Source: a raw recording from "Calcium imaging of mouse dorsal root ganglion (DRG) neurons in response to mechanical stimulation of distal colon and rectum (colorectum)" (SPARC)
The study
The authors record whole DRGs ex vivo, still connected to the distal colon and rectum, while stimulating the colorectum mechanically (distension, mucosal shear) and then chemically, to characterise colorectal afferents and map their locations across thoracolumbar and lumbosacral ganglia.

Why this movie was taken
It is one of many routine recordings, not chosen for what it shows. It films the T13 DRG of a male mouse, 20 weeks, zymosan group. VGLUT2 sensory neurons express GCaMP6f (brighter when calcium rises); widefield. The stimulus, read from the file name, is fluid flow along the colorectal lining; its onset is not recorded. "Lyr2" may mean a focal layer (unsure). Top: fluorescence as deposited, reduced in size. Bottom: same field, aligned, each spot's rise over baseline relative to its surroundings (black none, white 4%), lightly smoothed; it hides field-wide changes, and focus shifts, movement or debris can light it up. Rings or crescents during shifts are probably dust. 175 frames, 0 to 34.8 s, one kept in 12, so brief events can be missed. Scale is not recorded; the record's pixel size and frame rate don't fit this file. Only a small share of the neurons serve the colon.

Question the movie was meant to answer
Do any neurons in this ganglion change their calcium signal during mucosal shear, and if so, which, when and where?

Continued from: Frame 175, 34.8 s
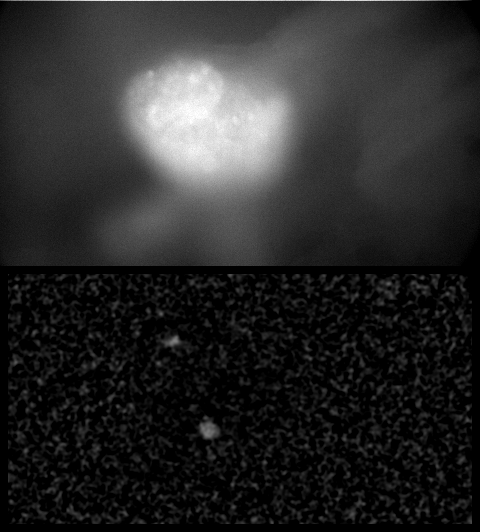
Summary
DRG neurons carry signals from peripheral endings to the spinal cord. Spikes that invade the soma open calcium channels, so GCaMP6f brightens and then dims as calcium is cleared. Most of this T13 ganglion kept a steady resting glow.

A mid-lobe soma in the upper lobe was already active at 0 s, mostly faded by 1.4 s, gave weak rises until about 6 s, and fired again near 10.8 and 12.6 s. A separate outer-side soma fired once, peaking at 11.8 s. A deep lower-half cell gave rises of about 1% near 5 and 7 s. A weak site in the outer flank rose near 22 and 25 s.

A different outer-flank neuron rose from 26.2 s, fired repeatedly, peaked near 29.8 s, faded to a trace by 33.2 s and briefly resumed at 33.8 s. The deep cell rose again from 30.2 s and an edge cell from about 32 to 33 s; both were still raised at the end.

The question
Partly. Some neurons change their calcium, but the movie cannot show that shear caused it. The clearest are the outer-flank neuron (26.2 to 33 s, peak nearly 5%), the deep cell (30.2 s to the end), the edge cell (about 32 s to the end), the mid-lobe soma (0 to 1 s, 10 to 13.4 s) and the outer-side soma (11.6 to 12.6 s). The ganglion stays still and sharp while these signals change, apart from two small steps that do not match them, so movement is a poor explanation. The site beside the outer-flank neuron is doubtful.

Flow timing is not recorded. The ganglion steps slightly at 5.2 s and back at 27.2 s, at the same times as in another shear recording of it, so flow probably ran between them. On that guess, the mid-lobe soma was active before flow, the early events fall during it, and most of the late activity falls at or after its end. That is not a simple response to flow. No broad group responded, although a field-wide rise would be hidden.

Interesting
1. The largest activity surrounds the supposed end of flow. It could be a delayed or off response, after-discharge in sensitised endings, or chance. I am fairly sure of the tissue steps and the firing, unsure of the link. Logging the pump, repeating trials with no-flow controls and comparing non-zymosan mice would test it.

2. Several somata recur in other recordings of this ganglion. The mid-lobe soma was active from about 9 to 26 s in another shear recording and also during probable distension; the edge soma rose late in both shear recordings; the outer-side place lit up during probable distension. They may therefore be colorectal afferents that sense more than one force, or simply neurons that often fire. In other work muscular-mucosal afferents answer both stimuli (PMC6513768), but that class was described only in the pelvic pathway (PMC6288476), which T13 does not serve. Confidence is low to moderate. Retrograde colonic tracing and local probing would decide.

3. The deep signal is a disc over twice as wide as the upper-lobe spots and lasts more than four seconds. Its earlier rises at the same place, and its growth while nothing moves, favour a large or defocused neuron over dust. Confidence is moderate. Confocal or two-photon refocusing, then blocking axonal conduction, would separate these.

